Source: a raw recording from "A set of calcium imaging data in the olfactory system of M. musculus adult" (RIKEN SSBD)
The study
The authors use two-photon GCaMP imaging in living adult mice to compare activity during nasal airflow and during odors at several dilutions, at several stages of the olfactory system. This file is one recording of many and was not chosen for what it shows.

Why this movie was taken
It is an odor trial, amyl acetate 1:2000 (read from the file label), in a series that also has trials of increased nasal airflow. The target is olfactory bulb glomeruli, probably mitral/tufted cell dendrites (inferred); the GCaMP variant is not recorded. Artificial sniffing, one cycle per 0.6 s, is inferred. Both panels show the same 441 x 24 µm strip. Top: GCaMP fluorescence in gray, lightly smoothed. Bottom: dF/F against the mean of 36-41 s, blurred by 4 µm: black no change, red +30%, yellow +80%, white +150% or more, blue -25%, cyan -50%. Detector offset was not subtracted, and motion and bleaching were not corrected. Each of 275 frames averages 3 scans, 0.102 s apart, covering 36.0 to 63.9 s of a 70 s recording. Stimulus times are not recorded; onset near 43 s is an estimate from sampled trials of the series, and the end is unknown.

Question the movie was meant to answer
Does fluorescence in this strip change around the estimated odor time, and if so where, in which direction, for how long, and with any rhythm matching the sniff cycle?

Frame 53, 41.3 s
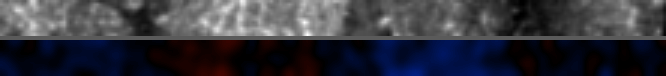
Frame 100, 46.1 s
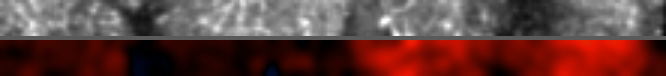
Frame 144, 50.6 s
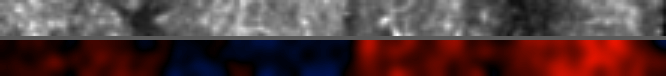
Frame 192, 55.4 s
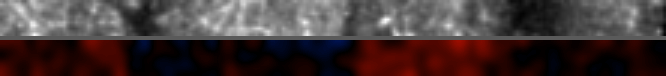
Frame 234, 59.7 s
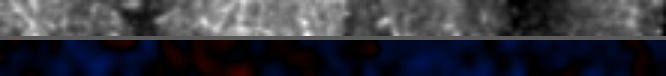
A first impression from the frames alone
A thin strip at the edge of an odor-excited territory holds a steady calcium signal that outlasts the neighbouring response by more than a second. The rim stays raised (about +16% by the notes) while the adjacent territory declines and pulses. It stands out at sniff troughs (50.3 and 52.7 s), is the only clearly raised structure at 55.9 s, and is still visible at 56.7 s. Its pulse is about a third of its neighbour's. Slow decay with little adaptation does not fit simple spill-over of neighbouring light, which should copy the neighbour's time course. It may be a periglomerular or external tufted cell process, an astrocyte if the sensor is not strictly neuronal, a separate small glomerulus clipped by the strip, or a slow vessel change altering light in the gap. The identity is a guess. The low baseline inflates dF/F.

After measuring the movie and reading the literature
Slow, lasting odor signal beside an excited glomerulus
In one odor trial in one mouse, a patch about 11 micrometres wide beside an odor-excited glomerulus brightened slowly, stayed level for about 12 seconds with little sniff rhythm, and faded one to two seconds after its neighbours; a nearby cell with slow calcium is a likely but untested cause.

This rests on one patch in one odor trial. No repeat odor trial, vessel dye, z-stack or cell marker is available, so repetition and cause are untested.

What is seen: two glomerular territories respond to the odor with sniff-paced pulses from about 43.1 s; the right one adapts strongly, and both fall near 55.2 s. In the dim gap at the left border of the nearer one, a patch about 11 um wide rises about 1.6 s later, holds a level plateau and half-falls at about 56.5 s. At 15 of 15 sniff troughs it stands above its neighbour in relative terms. In the tail it is 5.2-5.8 gray units up, when nine separate no-odor windows never exceed 0.6 either way. Both halves of the patch show it, the upper more. It is not the only place raised in the tail: parts of the left territory gain 2-4 units on mostly brighter tissue. The first reader was right on place, pulse size and delay, and missed the slow onset.

Could neighbouring light do this? Subtracting spill-over scaled from the pulses leaves a late, flat, slow signal; a generous local regression shrinks but keeps it. In the airflow trial of the same strip there is no plateau or positive tail, and 0 of 15 troughs stand above the neighbour. A slow filter of the adjacent glomerulus fitted to the odor trial predicts 49% there against 3% measured. Against this, airflow drives that neighbour harder only until about 50 s, the spill model does not reach zero in airflow, and a slow filter of the odor-tuned right glomerulus transfers partly. So the patch may just share odor tuning with that glomerulus.

Averaging, blur, offset and clipping do not produce the delay; motion is within 0.1 pixel. A vessel or local focus change remains possible: the lag fits, a local edge fit is ambiguous, but the gain has no paired loss and no plateau occurs in airflow.

Inference: a juxtaglomerular or tufted cell with slow calcium, about 50%; a clipped glomerulus or tuft, 25%; vessel or focus, 15%. Published work makes the behaviour ordinary: pulse-poor, long-lasting signals in and around glomeruli (PMC6397951) and tonic or slowly ending responses beside pulsed ones (PMC8059884). What is left as new is this single instance and its absence in one airflow trial. The source paper could not be found or read. Repeat odor trials, a wider field and a vessel or cell marker would settle it.

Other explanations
1. Clipped edge or tuft of another odor-tuned glomerulus, with slower response: about 25%. For: spans the strip height; time course partly predicted by a slow filter of the right, odor-tuned glomerulus. Against: only about 11 um wide, brightest in the upper half.
2. Vessel or focus change: about 15%. For: 1-2 s lag at both ends; no vessel or z-control; local edge fit moves -0.2 pixel during the odor, returning with the patch. Against: the gain sits on flat baseline and has no paired loss in the adjacent columns; whole-strip shift within 0.1 pixel in the odor trial; no plateau in airflow.
3. Astrocyte: about 7%. Slow kinetics fit; needs a non-neuronal sensor, while the record infers mitral/tufted dendrites.
4. Pure spill-over, offset or display effect: about 3%. A regression on four local neighbours over the whole trial shrinks the tail to +2.5 to +2.9 units, but against a pre-odor level of -1.5 and -0.7 to -1.2 from 56.8 s on.

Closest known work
Nearest, PMC6397951 (passages opened): two-photon imaging of juxtaglomerular cells; respiration-locked calcium in only a minor subset of traces, with slow cell-body kinetics as one offered reason; slow-rising and long-lasting glomerular responses. Same: slow, pulse-poor, outlasting. Differs: 2 s odor, many cells.
PMC8059884 (passages opened): tonic, facilitating and slowly returning glutamate signals that differ between glomeruli for one odor; tufted somata rise and decay slightly slower than the glomerulus.
PMC6597857 (passages opened): artificial inhalation; sister tufted cells differ; mitral/tufted responses can outlast sensory input.
PMC3578271 (passages opened): about 80% of responding juxtaglomerular cells lie within 20 um of their glomerulus; cites astrocyte responses to long odors.
PMC5890244 (opened): diverse sister mitral/tufted responses by abstract; nothing on tails in the passages found.
What is left as new: only this one instance, during a long odor, next to a pulsing glomerulus, and its lack of a plateau in one airflow trial.

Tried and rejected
- Movie processing: three-scan averaging (0.1 s) and 4 um blur cannot create a 1-2 s delay; the patch is also in the less blurred gray, on both halves. No identical successive frames. Clipping: no zero pixels in the patch, 0.08% saturated in the strip. The excerpt includes baseline before and 7 s after. The strip does cut the structure, so its shape and full size cannot be known.
- The uniqueness map was built from the patch's own residual and proves no independence.
- Whole-strip motion: within 0.1 pixel; local edge fit -0.2 pixel, ambiguous because the window overlaps the patch.
- Filtered neighbour: fails transfer to airflow. Filtered odor step also fails that transfer (error 778), as expected if the element does not respond to airflow. Filtered right glomerulus: only partly rejected.
- Fits made in airflow do not predict the odor plateau (2 to 5%, or -44%, against 48% measured).
- In airflow the patch darkens 10-13% afterwards along with its neighbours.
- First script failed on an import.

